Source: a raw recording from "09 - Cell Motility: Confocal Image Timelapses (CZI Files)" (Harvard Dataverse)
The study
Live cells carrying a constitutive red fluorescent reporter were imaged hourly in hydrogels (3D culture inferred) under three conditions: Control, Stiff and CondMed (inferred: untreated, gel stiffening, conditioned medium). Each had three gels and three fields per gel, in four sessions. Species, cell type and gel composition are not stated. The collection was made to track cell motility.

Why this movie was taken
It is one routine field, Stiff, gel 2, field 1, not chosen for what it shows. Confocal, 10x/0.30; both panels show the same 639 µm field (1.07 µm/pixel). Left, grey: red reporter, maximum projection of 27 planes (nominal step 5.67 µm). Right: the same signal in red over one middle brightfield plane, used by the authors to track gel drift. 9 frames, 1 h apart, labelled hours 37-45 (file clocks suggest about 2 h later); hour 0 and treatment timing are unknown. Drift in xy and focus is uncorrected: whole-field motion is gel or stage drift, and cells may brighten or fade by changing depth. Bright parts saturate. Brightfield also shows objects outside the imaged depth; large round outlines are unidentified.

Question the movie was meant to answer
Do individual cells move or change shape over these 8 h, once motion shared by the whole field is discounted?

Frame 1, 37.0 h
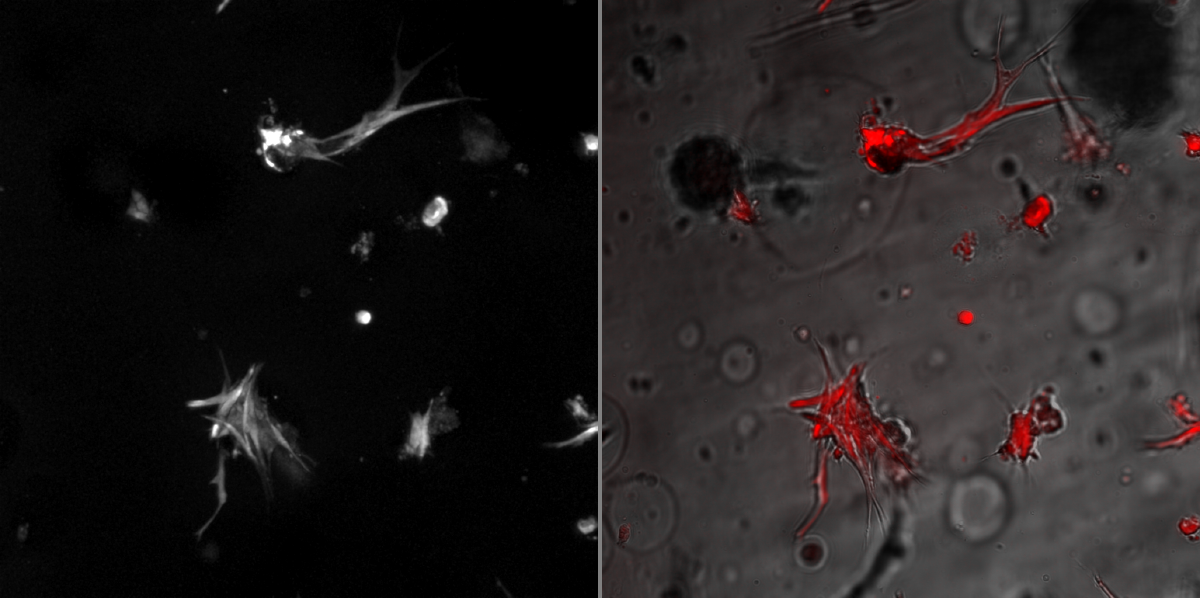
These are reporter-expressing cells of unstated type, sparsely distributed in what is probably a 3D hydrogel that has been stiffened. To move through such a matrix, a cell generally extends protrusions, grips the gel through adhesions and pulls with actomyosin. It must also squeeze through the network or degrade it, so stiffening can strengthen traction yet confine the cell. The hourly frames will test whether cells here extend, retract or travel relative to their neighbours, since motion shared by all of them would be gel or stage drift.

At 37 h the population is strikingly mixed. In the upper field, a very bright, lumpy body gives rise to a forked process roughly 200 µm long, and in the lower field a many-armed structure of similar span radiates straight, tapering extensions. Both are large enough that each is probably several cells. Their streaked reporter signal resembles bundled cytoskeleton, though the reporter's localisation is not given. These cells have evidently already spread into the gel. So has the hazy patch beside the fork, whose thin processes show in brightfield although most of it lies outside the imaged depth. Between them, a smooth cell about 15 µm across remains round, and an oval cell nearby has short dark extensions in brightfield that may belong to it. A dim, granular cluster could be a fragmenting cell or debris. One frame cannot show which are alive or moving.

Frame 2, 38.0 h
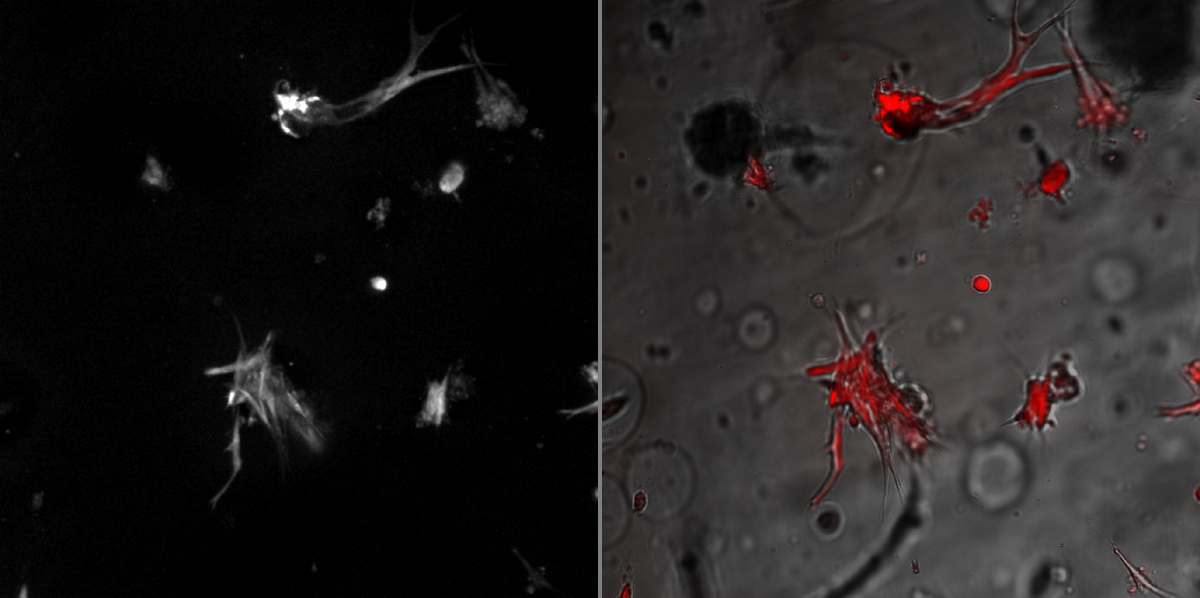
The cells held their positions in the gel this hour. The forked body, the round cell, the oval cell and the many-armed structure all shifted by the same roughly 40 µm in the same direction, so the gel or stage moved; distances between cells changed by no more than about 3 µm. The many-armed structure keeps its branching and reach, as expected if its arms are stably anchored, although an hourly interval would miss brief extension and retraction. The shift carried the fork's upper tips out of view, so only its lower branch can still be followed to its end, and that branch has kept its reach.

The hazy patch beside the forked process now resolves in the reporter into a lumpy body with thin processes. Those processes were already visible in brightfield at 37 h, so the spread cell came into the imaged depth and did not newly extend. The oval cell lost its bright rim and looks more uniform while keeping its outline. With focus shifting, that is probably a depth effect, though internal reorganisation cannot be excluded.

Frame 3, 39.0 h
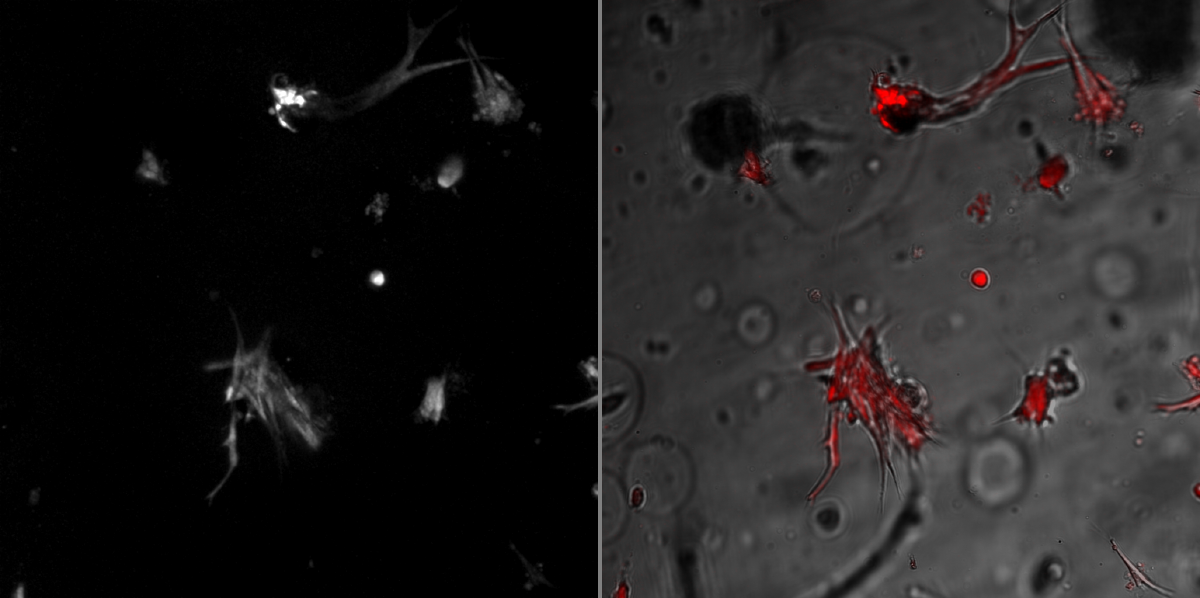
The cells are again holding their places in the gel. The round cell, oval cell, forked body and many-armed structure all shifted together by about 5-7 µm, so none measurably migrated. Since 37 h the most widely separated cells have also moved apart by up to about 5 µm, roughly in proportion to distance, as a slightly swelling gel would carry them.

The reporter fades by about three quarters in the forked process and nearly half in one upper arm of the many-armed structure, yet brightfield still shows that arm and the in-view part of the fork with the same reach. That argues against retraction. The round cell and background dim a little too, so some of the fading is field-wide, but the many-armed structure's lower flank and the fork's spread neighbour brighten at the same time, which fits different parts leaving and entering the imaged depth. The oval cell's reporter is now strongest at one end, within an unchanged outline, which is probably the same effect and not polarisation.

The round cell has stayed round for a third frame, without elongating or splitting. Mitotic rounding often lasts about an hour in cultured mammalian cells, so a cell that never spread, or is confined or dying, seems likelier than one dividing.

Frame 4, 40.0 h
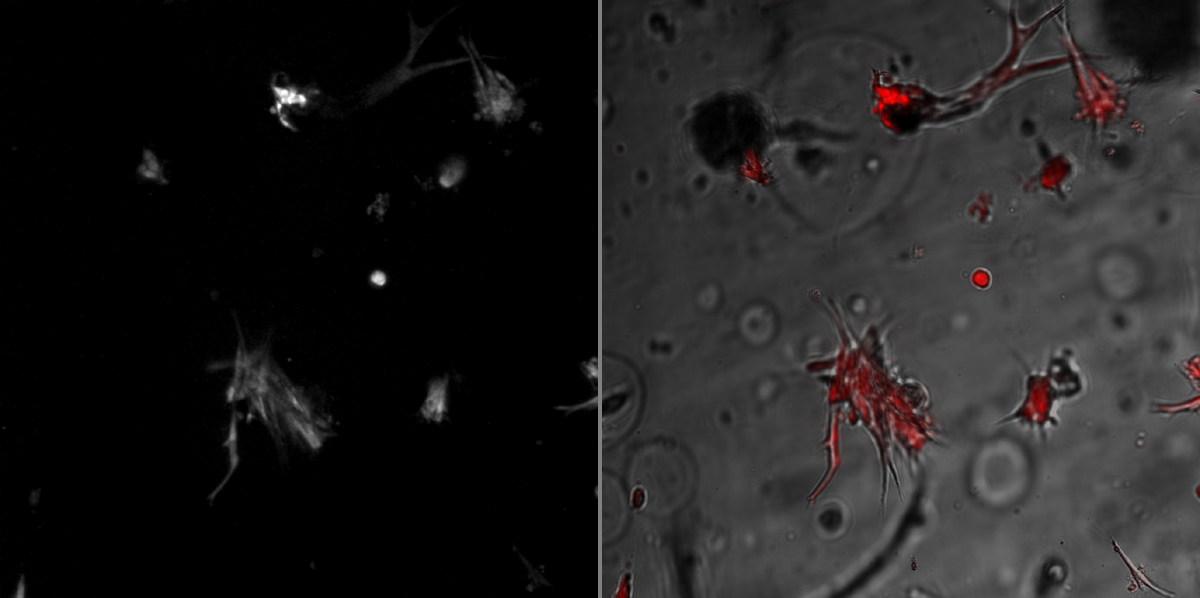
The cells stayed anchored for another hour. The round cell, oval cell, forked body and many-armed structure keep their spacing to within a few micrometres, and the small shared shift of about 1-2 µm is drift. The forked process and the upper arms of the many-armed structure lose more reporter signal, yet their in-view brightfield outlines keep the same reach and branching, so the cells have not retracted them. Two effects seem to be combined. The round cell and the background have also dimmed, which points to a field-wide loss from illumination, optics or bleaching, whereas the lower flank of the many-armed structure has brightened, which bleaching cannot do and a shift in depth can.

The oval cell is dimmer and now shows a small, darker spot inside an otherwise similar outline. This could be a vacuole or a nucleus that excludes the reporter, exposed as the imaged depth shifts, and need not be a new structure. Its brighter end has not moved, so the cell shows no sign of advancing in that direction. The round cell is unchanged in size and undivided in a fourth frame, which further weakens the case for ordinary mitosis but does not show whether it is viable.

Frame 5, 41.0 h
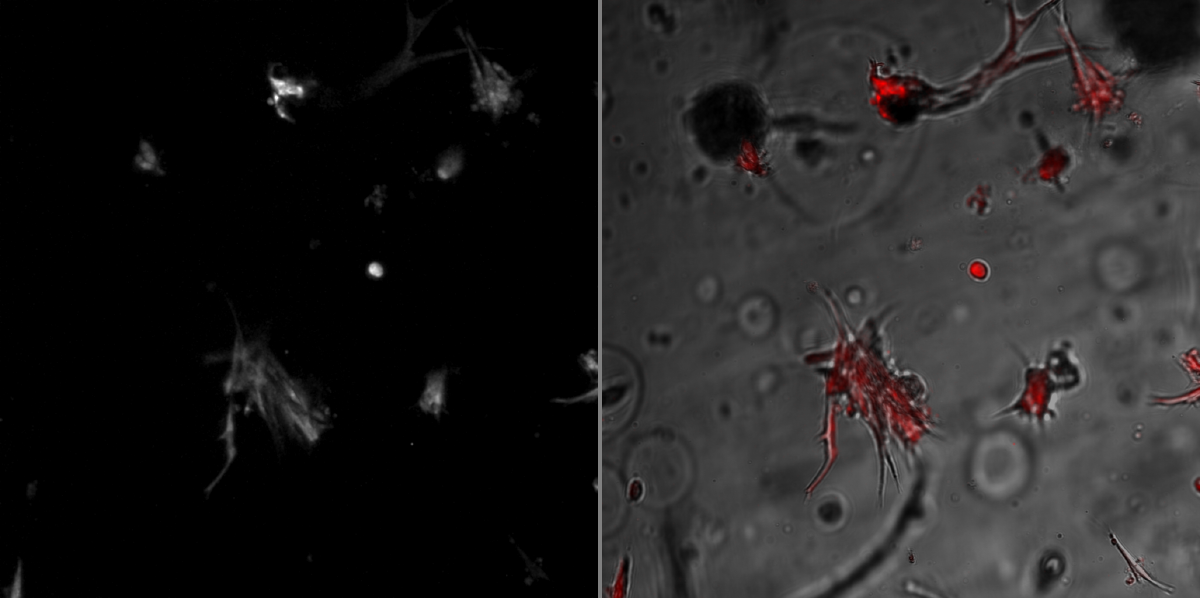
The cells remained in place for a fourth interval. The round cell, forked body and many-armed structure shared a displacement of about 8-9 µm, broadly followed by the surrounding non-cellular objects, so the gel or stage moved and the cells did not migrate through it. Over the four hours the distances between cells have grown smoothly by roughly 1.5-2% across the whole field. A swelling gel would separate all cells in that proportional way, whereas cells migrating individually would not.

The forked process lost nearly half its remaining reporter while its thick, branched brightfield outline persists. The round cell dimmed by about 8%, so part of this is common to the field, but the lower flank of the many-armed structure did not fade at all. Uniform bleaching is therefore a poor explanation for the fork, and movement out of the imaged depth fits better. One upper arm of the many-armed structure looks clearer, but its reach has not convincingly grown, so focus probably accounts for that too.

The round cell now has a wider dark margin around its reporter signal and looks slightly less circular. It has neither put out protrusions nor divided, and with focus shifting this is not yet evidence of spreading or swelling.

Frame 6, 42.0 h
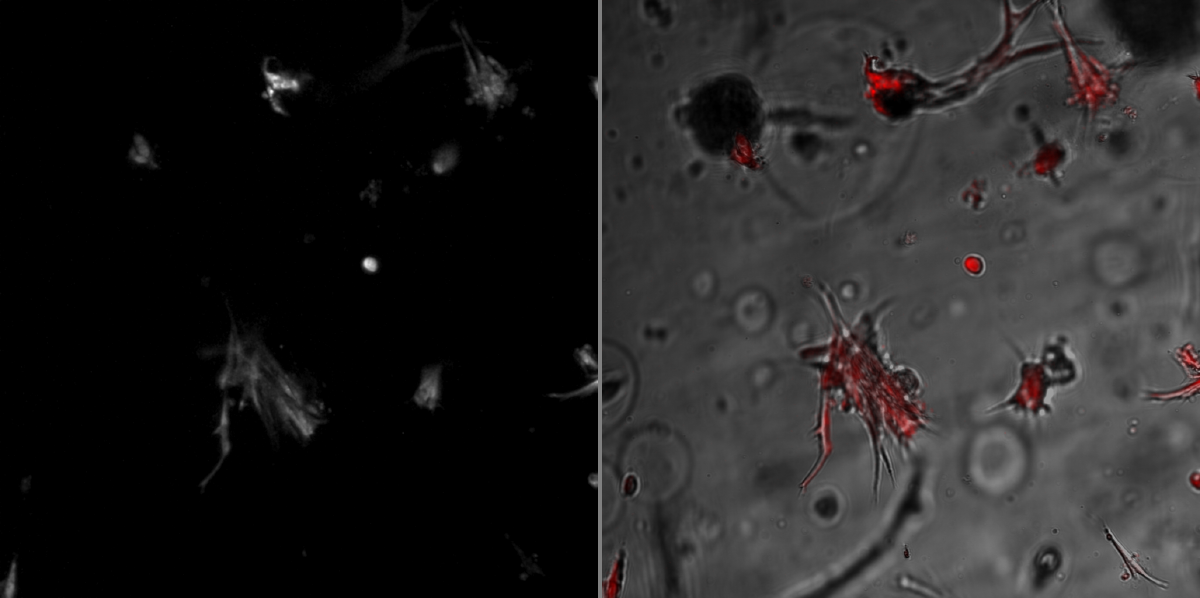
The cells again kept their places in the gel. The round cell, oval cell, forked body and many-armed structure all shifted by about 6-8 µm in the same direction, broadly together with the unlabelled objects around them. Once that drift is discounted, no cell shows resolvable migration, and the in-view arms keep their branching and reach.

The round cell's reporter now fills its outline unevenly, with a broader dark crescent on one side, but the outer rim is no larger and carries no protrusion. Its reporter has slipped gradually by about 4 µm against the brightfield rim since 37 h. The other cells' reporter and brightfield images have separated in the same direction, so the crescent is probably an optical offset that grows with defocus, and not a change inside this cell.

The oval cell's dark extensions on opposite sides carry little reporter, as they have since 37 h. They may belong to it or be neighbouring material at another depth. Neither has clearly lengthened, which again suggests anchored or confined cells.

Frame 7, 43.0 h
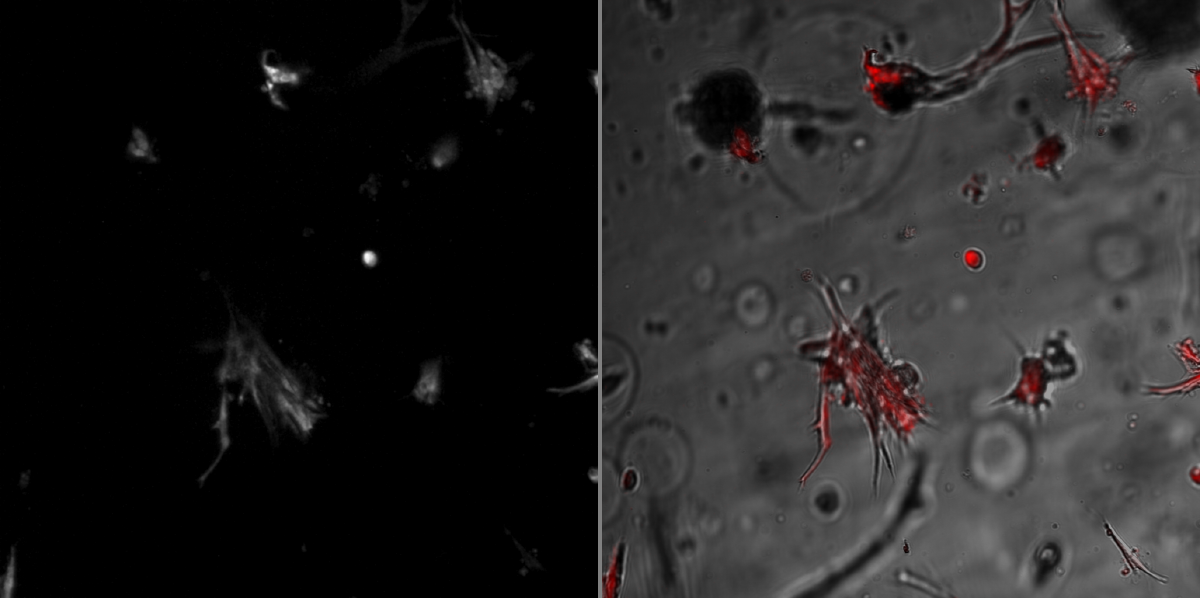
The cells stayed anchored for another hour. The round cell, oval cell, forked body and many-armed structure moved broadly together with the unlabelled round objects by about 5-7 µm, so this was again gel or stage drift, and any residual difference is only a micrometre or two.

A thin upper process of the many-armed structure looks broader and darker in brightfield than it did at the start. That change has built up over several hours, with little difference from 42 h and no change in reach, while a granular body beside its tip has become sharper. A process leaving focus as its neighbour enters it explains both, so nothing here shows the arm straightening or being pulled taut.

The round cell keeps its off-centre reporter and dark crescent without budding or a clear change in size. The offset is still creeping in the same direction as in the other cells, which favours an optical cause over reporter being excluded from part of the cell.

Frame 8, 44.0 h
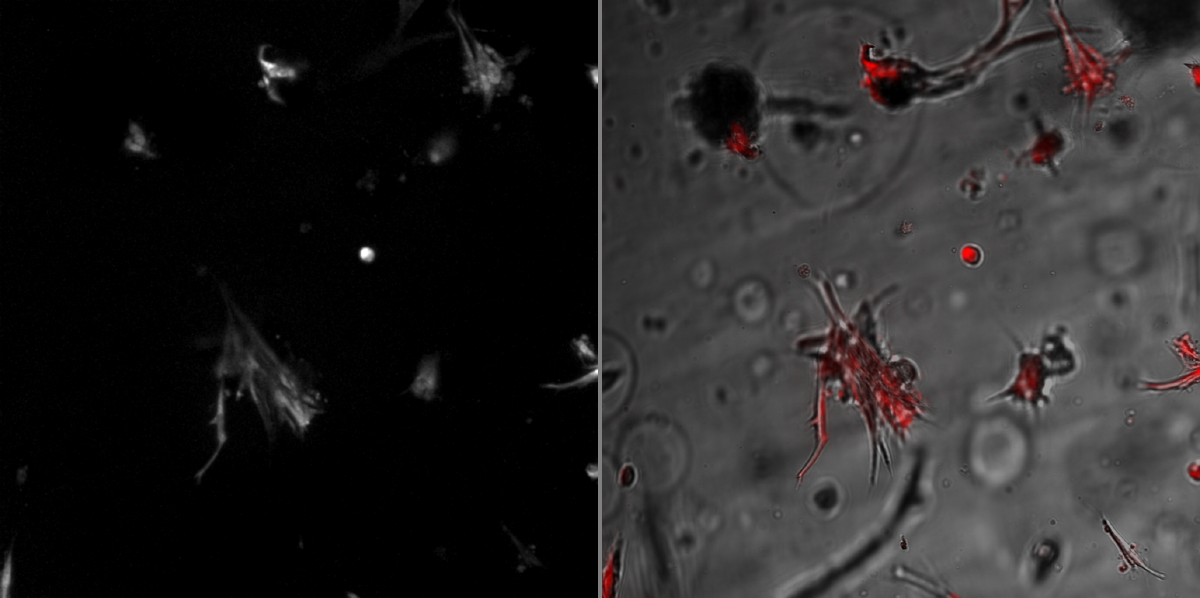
The cells stayed anchored for a seventh interval. The round cell, forked body and many-armed structure moved broadly with the unlabelled objects by about 4-6 µm, so this was drift, and any residual motion is within a few micrometres.

The clearest change is inside the many-armed structure, where a second, straighter reporter strand now runs from its upper process down one flank, beside the curved strand seen in earlier frames. It lies within an unchanged brightfield outline, so the imaged depth has probably reached a different bundle or cell layer, and the arm has neither grown nor straightened. Reporter also recovers in the round cell, by about a fifth, in the fork's spread neighbour and in the background. Recovery is hard to explain by bleaching, and one shared so widely points to illumination or optics more than to any cell's expression.

The rounded, weakly labelled body on the structure's flank, roughly 25-30 µm across, also persists. Ordinary blebs retract within a minute or two (PMC4632591), so an attached rounded cell or other object is likelier.

The round cell's reporter fills a slightly rounder area, but the dark crescent remains, with no protrusion or division.

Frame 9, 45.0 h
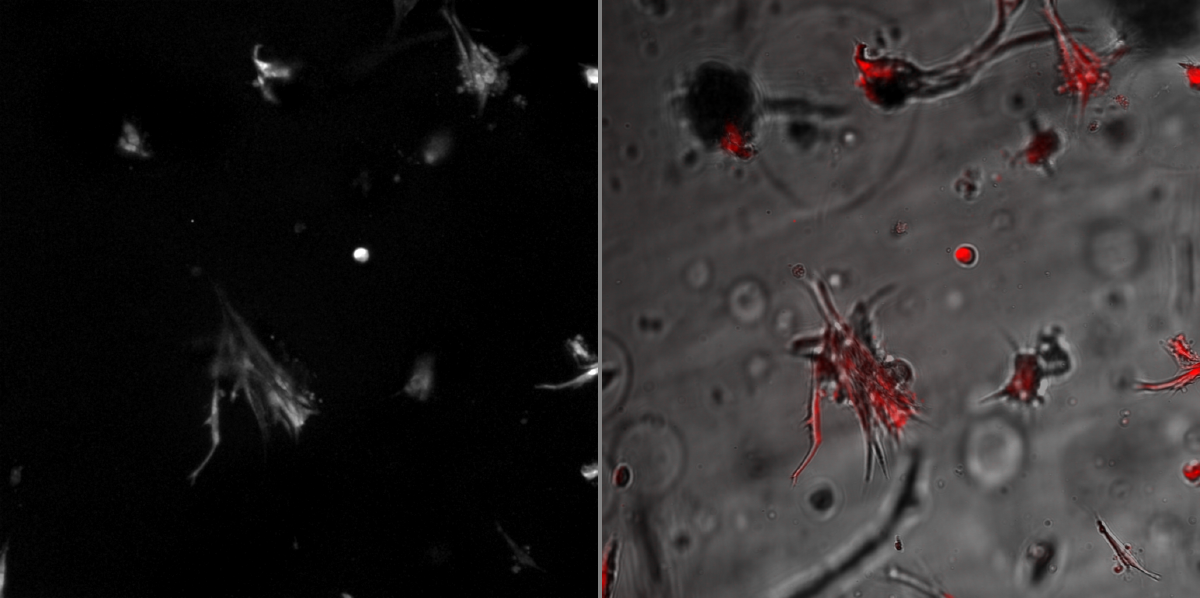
The cells end the series still anchored. The round cell, forked body and many-armed structure moved broadly with the unlabelled objects by about 6 µm, which is drift, and their spacing is unchanged this hour within a micrometre or two. The brighter cells at one edge were already in view at 37 h; the drift is carrying them back and the whole field is brightening, so they are not invading.

The many-armed structure keeps its branching and reach. The second reporter strand along its flank remains, again within the same brightfield outline, so there is still no case for active pulling. A granular, weakly labelled body about 15 µm across holds its place just beyond the upper process's tip. It could be a cell fragment or a dying cell, and the arm has not advanced on it. The round cell keeps its dark crescent without spreading or dividing.

Across eight intervals, distances between cells grew by about 2.5-3% on average, fastest at first, as a swelling gel would carry them, and no cell clearly migrated or remodelled beyond that. Firm adhesion, confinement or low activity could each hold them; slow creep or brief protrusions could be missed, and this field alone cannot credit stiffening.

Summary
These cells probably spread in the gel by extending arms, gripping through adhesions and pulling with actomyosin, though the movie labels none of that machinery. By 37 h, spread multi-armed structures, compact cells and a round cell already coexist. From 37 to 38 h everything shifted about 40 µm together, carrying the fork's upper tips out of view, and smaller shared shifts followed. The many-armed structure kept its main branches to 45 h, and the round cell neither spread nor divided.

Distances between cells grew smoothly by about 2.5-3% over 8 h, fastest at first. The four stiff fields measured (three gels) expanded by about 2.4-3.8%, while two control fields stayed within about 0.3%. Gel swelling is the likeliest cause and may drive some of the drift, though nothing here reports water uptake.

Reporter fell across the field to about 42 h and recovered afterwards; background did the same in other gels of this session, so illumination or optics is a likelier cause than expression. On top of that, the fork and some arms faded while the many-armed structure's lower flank brightened, as a shift in depth would produce. Blurred unlabelled objects slid roughly 15-20 µm relative to the cells. The cells' own brightfield outlines slid 2-11 µm relative to their reporter in the same general direction, so this is at least partly optical and probably explains the round cell's dark crescent.

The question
Mostly answered for travel within the plane. No individual cell shows clear migration: some pairs separated by up to about 17 µm, but uniform expansion accounts for most of it, leaving a typical residue of about 3 µm. Shape is less certain. The in-view main arms persist in every frame, and the second reporter strand seen at 44-45 h lies within an unchanged outline. Hourly imaging can catch remodelling: in one control field, a spread cell lost a long process between about 40 and 43 h and put out a new one by 45 h. Brief protrusions, slow creep and movement in depth remain untested, and so few cells cannot implicate stiffening.

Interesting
First, the forked process and its spread neighbour cross near their tips throughout. They could be in contact or forming a network, but one lost nearly all its reporter while the other gained, which suggests they lie largely at different depths. I have low confidence in contact; full z-stacks with junction and membrane labels would test it.

Second, the granular cluster above the round cell keeps its place and brightfield form but has lost its visible reporter by 45 h. It could be a dying cell leaking reporter, yet the oval cell and the fork faded about as much, so focus and optics suffice. My confidence in death is low; caspase and membrane-permeability dyes with deeper stacks would distinguish these.

Third, rounded, reporter-poor lobes sit against the many-armed structure and its lower right neighbour throughout. They might be attached dying cells, low-expressing cells or vacuolated parts of the same cell. I am fairly sure they persist, but unsure what they are; nuclear, membrane and viability labels at higher magnification would tell.

